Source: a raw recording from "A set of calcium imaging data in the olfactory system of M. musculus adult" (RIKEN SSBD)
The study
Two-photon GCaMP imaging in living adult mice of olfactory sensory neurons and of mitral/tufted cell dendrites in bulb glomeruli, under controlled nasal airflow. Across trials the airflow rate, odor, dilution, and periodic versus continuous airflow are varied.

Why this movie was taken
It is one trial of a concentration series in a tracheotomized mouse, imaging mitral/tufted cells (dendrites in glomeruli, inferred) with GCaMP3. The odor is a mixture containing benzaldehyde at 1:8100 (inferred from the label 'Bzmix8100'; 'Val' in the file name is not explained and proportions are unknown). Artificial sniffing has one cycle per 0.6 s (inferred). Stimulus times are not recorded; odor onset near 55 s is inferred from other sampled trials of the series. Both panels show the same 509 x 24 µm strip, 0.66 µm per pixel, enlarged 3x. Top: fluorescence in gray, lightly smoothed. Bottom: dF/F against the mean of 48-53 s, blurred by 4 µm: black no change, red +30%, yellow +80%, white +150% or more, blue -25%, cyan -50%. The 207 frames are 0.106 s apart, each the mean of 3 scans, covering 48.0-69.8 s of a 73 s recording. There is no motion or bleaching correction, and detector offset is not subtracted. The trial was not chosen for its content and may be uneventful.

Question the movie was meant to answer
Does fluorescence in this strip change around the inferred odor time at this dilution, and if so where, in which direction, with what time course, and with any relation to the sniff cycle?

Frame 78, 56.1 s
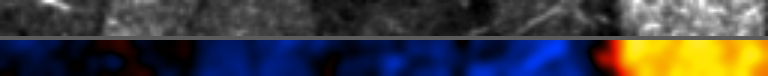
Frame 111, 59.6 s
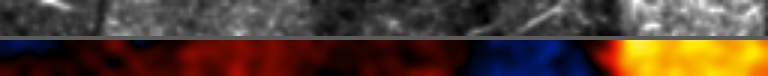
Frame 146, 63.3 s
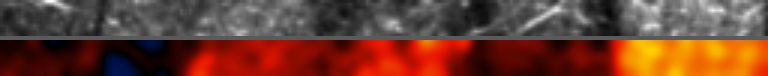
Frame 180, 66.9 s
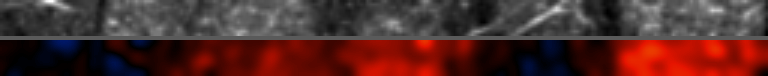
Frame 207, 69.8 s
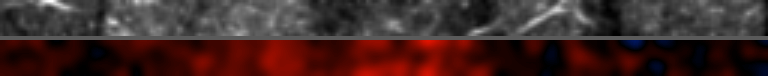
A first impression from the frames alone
Sniff-driven activity gives way to a second, almost unmodulated rise after the inferred odor offset. Seen: the kymograph shows strong peaks every sniff until about 61.2 s, a dip near 61.6 s, then a renewed rise to about 60% lasting seconds with little ripple. A single GCaMP3 decay cannot produce a dip followed by a rise. Inference: continuous residual odorant, an off-response, or self-sustained dendritic activity among tufts. The rise coincides with the other patches switching, which suggests a common change in odor or airflow delivery.

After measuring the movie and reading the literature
Glomerulus flips its sniff rhythm after odor ends
In one trial, when the odor apparently stopped, one odor-excited patch of a mouse's smell centre stayed active for several seconds and dimmed instead of brightening with every artificial sniff, while its five neighbouring patches kept the normal rhythm.

Three decisive tests cannot be run here: other trials, odor and pressure traces, and imaging of the sensory axons. What follows is one glomerulus in one trial.

Before odor, every patch of this olfactory-bulb strip brightens with each artificial sniff (one per 0.60 s). Near 55.2 s the right-hand glomerulus is strongly excited and its ripple grows about 2.5-fold. The first reader saw this rhythm give way, near 61.6 s, to a dip and a second, smoother rise. The pixels confirm it: last ordinary peak 61.23 s, minimum 36% at 61.65 s, 58-59% by 62.3-62.9 s, then decline. Whole-cycle means also rise, from 46% to 56%, and a single decay fails.

The correction concerns the rhythm. The dip is largely the normal trough; the next peak is missing, and afterwards the ripple is small but upside down. It was inverted in 13 of 13 later cycles, against 0 of 11 at baseline and 0 of 9 during odor. Five other patches had none inverted in 65 later patch-cycles. All 13 image columns inside the glomerulus reversed and none of 50 to its left did. The inversion lasts to the end of the movie, about 8 s.

Could the processing have made this? Motion is small, frames do not repeat and saturation is negligible. Stray light from neighbours would have the opposite sign. An artificial in-phase ripple passed through three-scan averaging, 8-bit display and gamma stayed in phase. The absolute size is uncertain because black level differs between panels.

The artificial sniff therefore did not become continuous, and an ordinary second odor pulse is unlikely. The reader's suggestions (residual odor, off-response, self-sustained activity) may explain the raised level; only some forms of residual odor explain the reversal.

Cause and mechanism are untested. I infer that odor ended near 61.3 s, excitation persisted, and each clean-air sniff then lowered activity, through inhibition or in the sensory neurons. Against simple versions: the inverted ripple grew while the raised level fell (r=-0.90), which fits washout or leftover odor poorly; two other patches with raised late activity did not invert; and the weakly odor-excited patch did not either. Other patches' phases also drift by up to 30°. Leftover odor arriving in the opposite half of the flow cycle is still possible.

The record has no paper and the probable source, Iwata et al. 2017, could not be read. The nearest opened paper, PMC8059884, reports tonic or sniff-locked glutamate input and slow post-odor declines; PMC3578271 reports offset-responding juxtaglomerular cells. What remains new, in the passages read, is the reversed sniff modulation at the inferred offset in one glomerulus.

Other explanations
1. Residual odorant arriving in the opposite flow phase (backflow, tubing, mucus): explains sign and restriction to a sensitive glomerulus; against it, ripple grows as tonic signal decays. Not excludable without odor and pressure traces. About 20%.
2. Airflow becomes continuous (the first reader's refuter): the other five patches keep their rhythm, 0 of 65 patch-cycles inverted. About 3%.
3. Second ordinary odor pulse: predicts in-phase ripple; 0 of 13 cycles were in phase. About 4%.
4. Indicator decay alone: cannot rise or invert. About 1%.
5. Imaging or processing: motion small, no saturation in this epoch; leakage from neighbours would be in phase; averaging, 8-bit and gamma do not invert a synthetic ripple. About 2%.
6. Self-sustained dendritic activity or a pure off-response: may supply the tonic level; neither by itself predicts inversion. Not separable here.

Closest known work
Nearest: PMC8059884 (opened selected passages). Glutamate input to mitral/tufted dendrites can be respiration-locked or tonic, and some increases return slowly to baseline after odor offset. Same: a tonic component and a slow post-odor decline. Left as new: reversal of the sniff-locked component at the inferred offset, in one glomerulus.
PMC7378796 (opened passages): sniff-locking without odor in sensory axons and projection neurons. Same: sniff-locked baseline calcium. Differs: phase compared across brain states, not after odor.
PMC3578271 (opened passages): juxtaglomerular OFF cells and rebound after inhibition. Differs: other cell class, no inverted rhythm after excitation.
PMC6397952 (opened passages): mitral/tufted cells responding to concentration decrements. Differs: spikes per sniff, no phase inversion in the passages read.
PMC8578712 (opened passages): mitral/tufted suppression persists with GABA-B blocked. Differs: no post-odor inversion.
PMC3610170 (opened passages): apparent offset responses from sniff bursts in awake mice; here sniffing is artificial and regular.
PMC8127944, PMC9008203, PMC7335155, PMC5719977 (opened passages): no match found. Papers were read as passages, not in full.

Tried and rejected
Rejected: indicator decay with in-phase ripple; loss of periodic airflow; neighbour light leakage (wrong sign); motion, frozen frames, saturation (the first motion run failed on a software argument in a check and was redone); a subset of pixels (15 of 15 blocks); chance periodicity; detrending or display panel choice (13 of 13 in all four combinations); averaging, 8-bit and gamma (synthetic ripple). My own first idea, a clean-air dip on a high plateau, was weakened: the ripple grows as the plateau falls. Crude deconvolution depends on the assumed time constant and is only illustrative. Ten searches found no report of the inversion.

